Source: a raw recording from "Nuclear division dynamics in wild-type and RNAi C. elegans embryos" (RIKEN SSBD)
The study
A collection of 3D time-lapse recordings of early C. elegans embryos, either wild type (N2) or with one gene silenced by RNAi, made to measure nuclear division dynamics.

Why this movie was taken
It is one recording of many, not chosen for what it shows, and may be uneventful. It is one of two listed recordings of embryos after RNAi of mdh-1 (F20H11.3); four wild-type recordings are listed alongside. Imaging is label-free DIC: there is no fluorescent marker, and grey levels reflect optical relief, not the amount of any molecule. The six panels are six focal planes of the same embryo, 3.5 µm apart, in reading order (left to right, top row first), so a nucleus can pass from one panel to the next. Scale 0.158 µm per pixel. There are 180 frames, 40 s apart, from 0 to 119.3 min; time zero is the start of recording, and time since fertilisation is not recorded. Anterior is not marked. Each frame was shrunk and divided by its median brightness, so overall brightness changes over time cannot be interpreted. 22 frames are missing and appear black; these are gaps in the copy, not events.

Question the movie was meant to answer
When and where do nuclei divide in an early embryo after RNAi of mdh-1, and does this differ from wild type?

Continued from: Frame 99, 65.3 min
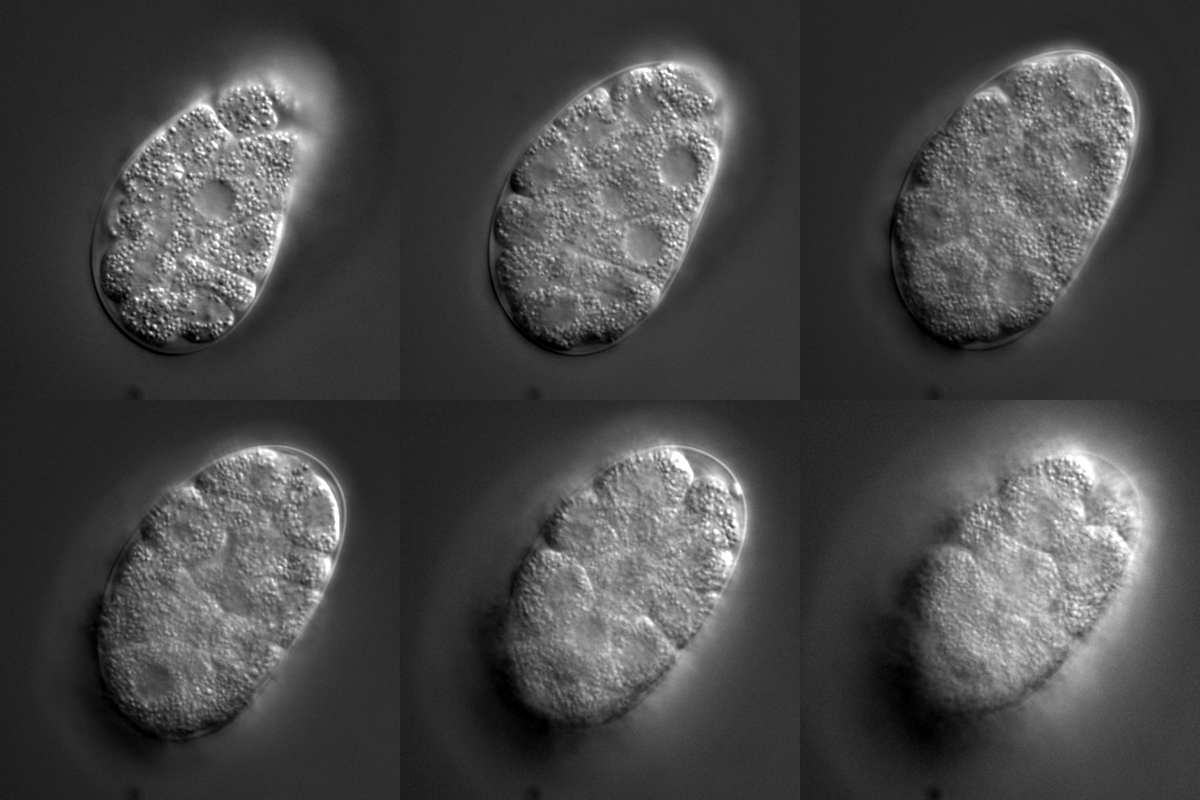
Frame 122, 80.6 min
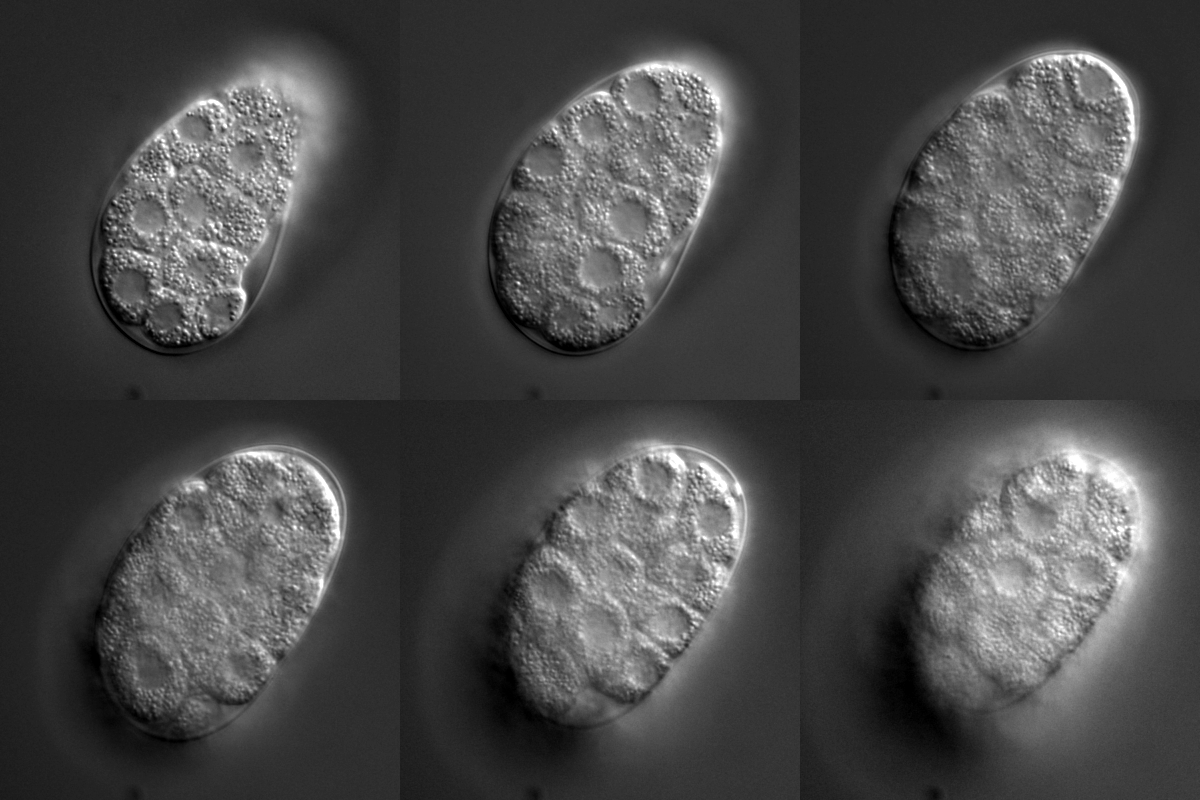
P3, the AB descendants and then the MS daughters complete their divisions, taking the embryo to about 26 cells, the stage at which gastrulation starts in wild type (PMC3583717). P3 is cleft in two by 66.0 min. The daughter beside probable Ep, smaller and next to the flank, is probably germline P4, and the other D. New boundaries partition AB cells by 68.0 min, supporting the cytokinesis suspected at 65.3. Their nuclei reappear as small clearings, then grow into sharp, round compartments by 80.6 min, as nuclear import swells them; the next AB mitosis is not evident.

Both MS daughters keep large nuclei to about 71.3 min. Their outlines give way to broad clear zones by 73.3, clefts cut in by 74.6, and boundaries and small new nuclei follow by 76–77 min, about 21 minutes after these cells were born.

Probable Ea and Ep retain large round nuclei throughout. In wild type, Ea and Ep lengthen their cycle to about 42 minutes, against 22–24 for MSa and MSp (PMC4152275), and ingress with apical actomyosin contraction.

A space widens under the shell beside the E cells and P4, compatible with early gastrulation, but cell rounding could also open it. At 80.6 min the outlines of the two large C-daughter nuclei begin to soften. No mdh-1 RNAi delay is obvious.

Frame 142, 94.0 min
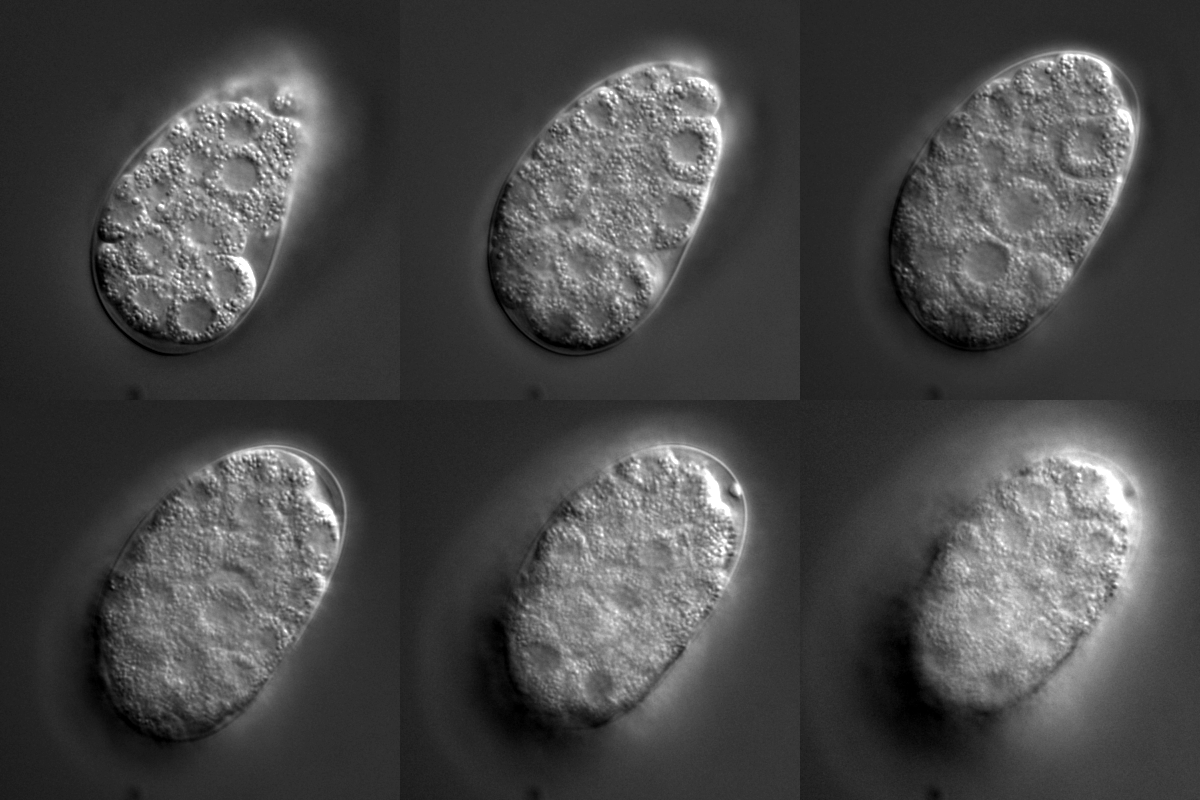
The AB lineage carries out its sixth, less synchronous mitosis, after the two C daughters have divided ahead of it. The large deep posterior nuclei, which can be followed back to C's division, lose their outlines by 82.0 min; new boundaries cross that region by 83.3 min and faint clearings return by 87.3. C's daughters have thus cycled in about 23 minutes.

Many anterior AB nuclei are still round at 87.3 min, but outlines have gone in several shallow and deep cells by 89.3. By 94.0 min smaller cells, some with small clearings, and new clefts at the anterior end suggest that many have cleaved, though overlap prevents a count. About 25 minutes separate this envelope breakdown from the last. Wild-type AB cycles also lengthen as cells shrink, mainly in interphase (PMC4309120), so this does not by itself implicate mdh-1.

The two large nuclei of probable Ea and Ep become clearest one plane deeper, about 3.5 µm, between about 83 and 91 min. This strengthens the case for gastrulation, in which E cells move inward, though rolling could contribute. At 94.0 min Ea's outline is only starting to soften.

The rounded posterior cell beside the gap, probably P4, and probable MS-lineage cells also keep their nuclei, so timing remains lineage-specific.

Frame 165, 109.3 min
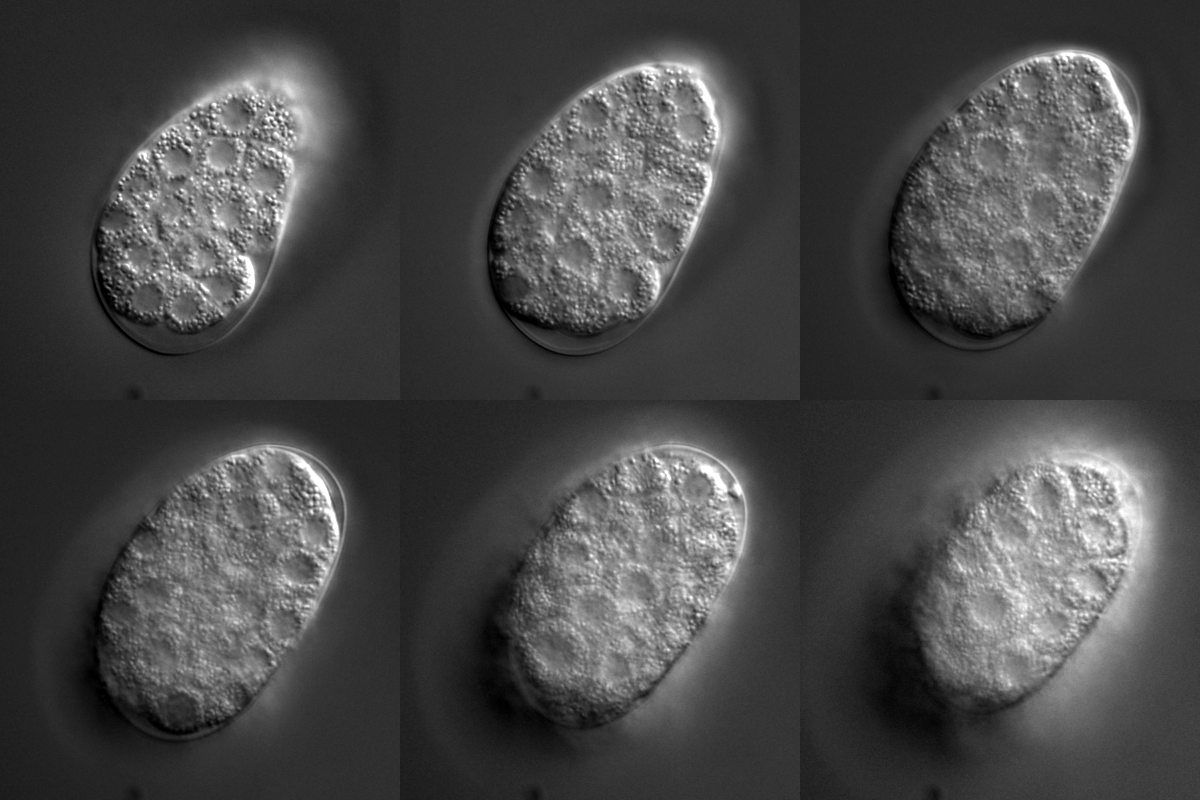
The AB descendants leave their sixth-round mitosis and enlarge interphase nuclei, while the E and MS lineages divide, so the embryo has probably passed 40 cells, though overlap prevents a count. By 104.0 to 109.3 min, small round nuclei reappear through all planes, including the previously hazy deep anterior region, and no new synchronous AB mitosis has begun.

Probable Ea loses its nuclear outline by 95.3 min, and Ep by 96.7, when a long clear zone, probably its spindle, lies in its place two planes below the shallowest. Their furrows are not resolved, but entry into mitosis about 40 minutes after birth fits the 42-minute cycle of wild-type Ea and Ep (PMC4152275), and it happens after they have moved inward. Shallow, probably MS-lineage cells lose their large nuclei at about 97–99 min; by 101.3 smaller nuclei occupy that region, so they have probably divided.

A sharp crescent among the inner cells persists from about 101 to 108 min, too long for a spindle. It is probably a small fluid space, perhaps the remnant of the tiny blastocoel known in wild type (PMC3583717).

The flank gap, deep at 96.6 min, largely closes by 109.3 min as neighbours spread over it. In wild type, mesodermal, AB and P4 cells extend to seal over the E cells, though relaxing mitotic rounding could contribute. The rounded posterior cell, probably P4, keeps its nucleus, while space opens under the posterior shell, probably through repacking. No mdh-1 RNAi defect is obvious.

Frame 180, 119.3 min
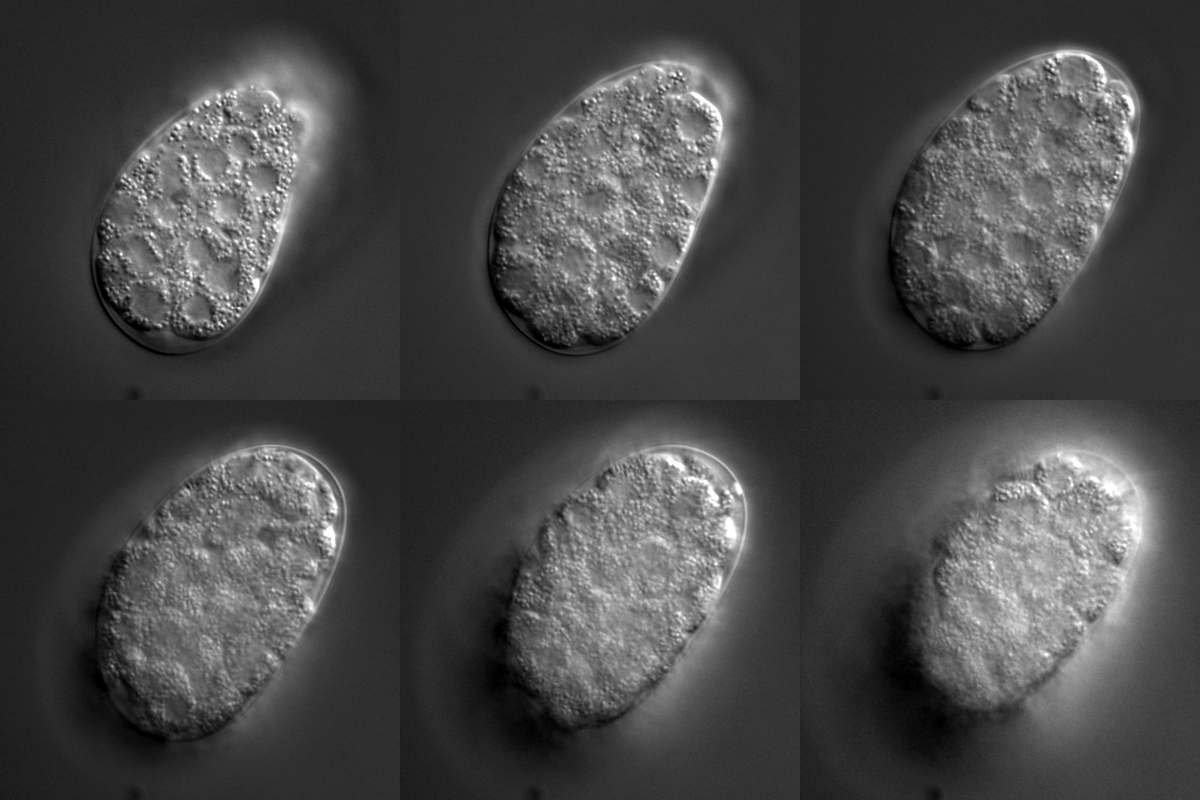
The AB descendants probably enter their seventh round of mitosis as the recording ends, led by the deep cells. Their nuclei are still distinct at 110.6 min. A large deep posterior nucleus, whose lineage is uncertain, remains sharp at 112.6 and has lost its outline by 114.6. By 119.3 min few nuclei remain in the deep planes, suggesting widespread envelope breakdown, although focus there is poor. Anterior cells bulge and notches deepen between them from 116.0 min, as expected from mitotic rounding or early cytokinesis; completed divisions cannot be counted. The interval since the last AB breakdown is again about 25 minutes.

Many shallow cells, including the large posterior ones, keep round nuclei, so timing remains staggered. The remaining flank notch beside the rounded posterior cell closes by about 112.6 min, and the space under the posterior shell narrows. This supports neighbours spreading over ingressed cells, though repacking could contribute.

No mdh-1 RNAi defect is obvious, but knockdown is unverified and subtle delays require measured wild-type comparisons.

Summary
The embryo divides on maternal supplies, while unequal divisions create lineages with their own clocks. The zygote lost its pronuclear envelopes by 1.3 min and split into a larger AB and smaller P1 by 8 min. AB furrowed at about 19 min and P1 about two minutes later. AB's spindle formed across the embryo and swung by roughly 50° during division, so its daughters ended up staggered. The four cells then settled into a diamond, whose contacts in wild type carry Notch and Wnt signals.

Each round repeated the same cycle: granule-free nuclei swelled, lost their outlines, gave way to spindle zones and re-formed after cleavage. In the third round the ABa/ABp pair divided first (about 32–33 min), then EMS (35–37) and P2 (39–40). AB descendants lost their envelopes again near 46, 61–64, 87–89 and probably from 114 min. Other lineages kept their own schedules: C divided at about 60 min, P3 at 65–66, the MS daughters at 74–76, the C daughters at 82–83, and the E daughters entered mitosis only at 95–97. Between about 83 and 91 min the two E nuclei moved about one plane deeper, and neighbours closed over the flank gap by 112.6 min, consistent with gastrulation. The embryo was still dividing at the end.

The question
Largely for this embryo, only weakly for the gene. The movie times the early divisions well, usually to within one to three minutes. The frames at 0–9.3, 16.7–21.3, 28.7–40 and 44.7–66 min show where and in what order nuclei divide. AB-lineage breakdowns come about 15–17 minutes apart through the fifth round, then about 25. After about 65 min, overlapping cells and poor deep focus make counts and AB-cell names uncertain.

Division order, asymmetry and spindle orientation look like wild type. Bursts of cell movement at successive AB-lineage cleavages come about 13, 15–16, 18–19 and 23–24 minutes apart here, and about 13, 15–17, 15–17 and 24–25 in two wild-type recordings. A second mdh-1 RNAi embryo gives about 13, 15 and 19. The E and MS daughters also keep close to published wild-type cycles, about 42 and 22–24 minutes (PMC4152275). So there is no delay larger than a few minutes. The slightly longer third interval in both RNAi embryos is within the uncertainty left by missing frames. Temperature and knockdown are unknown, and two embryos cannot reveal a small difference.

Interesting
1. *Cell-cycle lengthening.* AB cycles lengthen from about 15 to 25 minutes and lose synchrony as cells and nuclei shrink (27.3, 58.0, 119.3 min). The two wild-type recordings lengthen in the same way, and wild-type AB cycle time is known to rise as cell volume falls, mostly in interphase (PMC4309120), so this is normal rather than an mdh-1 effect. Its cause is not shown here. Tracking histone and PCNA reporters in embryos of altered size, with and without checkpoint kinase depletion, would test limiting replication factors.

2. *Turning of dividing cells.* AB's spindle swings by about 50° between 17.3 and 19.3 min, and between about 38 and 42 min nuclei on one flank rise about one plane while opposite nuclei sink, continuing after P2 furrows. Chiral cortical flow skews AB-lineage spindles in wild type (PMC7394549) and could contribute to both, or passive repacking within the shell. I am confident of the swing and moderately sure of the roll. Imaging cortical myosin while perturbing RhoA or formin activity, and removing shell confinement, could separate these.

3. *Metabolic robustness.* mdh-1 encodes the mitochondrial malate dehydrogenase (PMC3589421). Near-normal progress despite its RNAi could mean stored energy or alternative pathways suffice, or that knockdown was weak. My confidence is low. Measuring protein and ATP levels, and comparing many timed embryos with controls, would distinguish them.

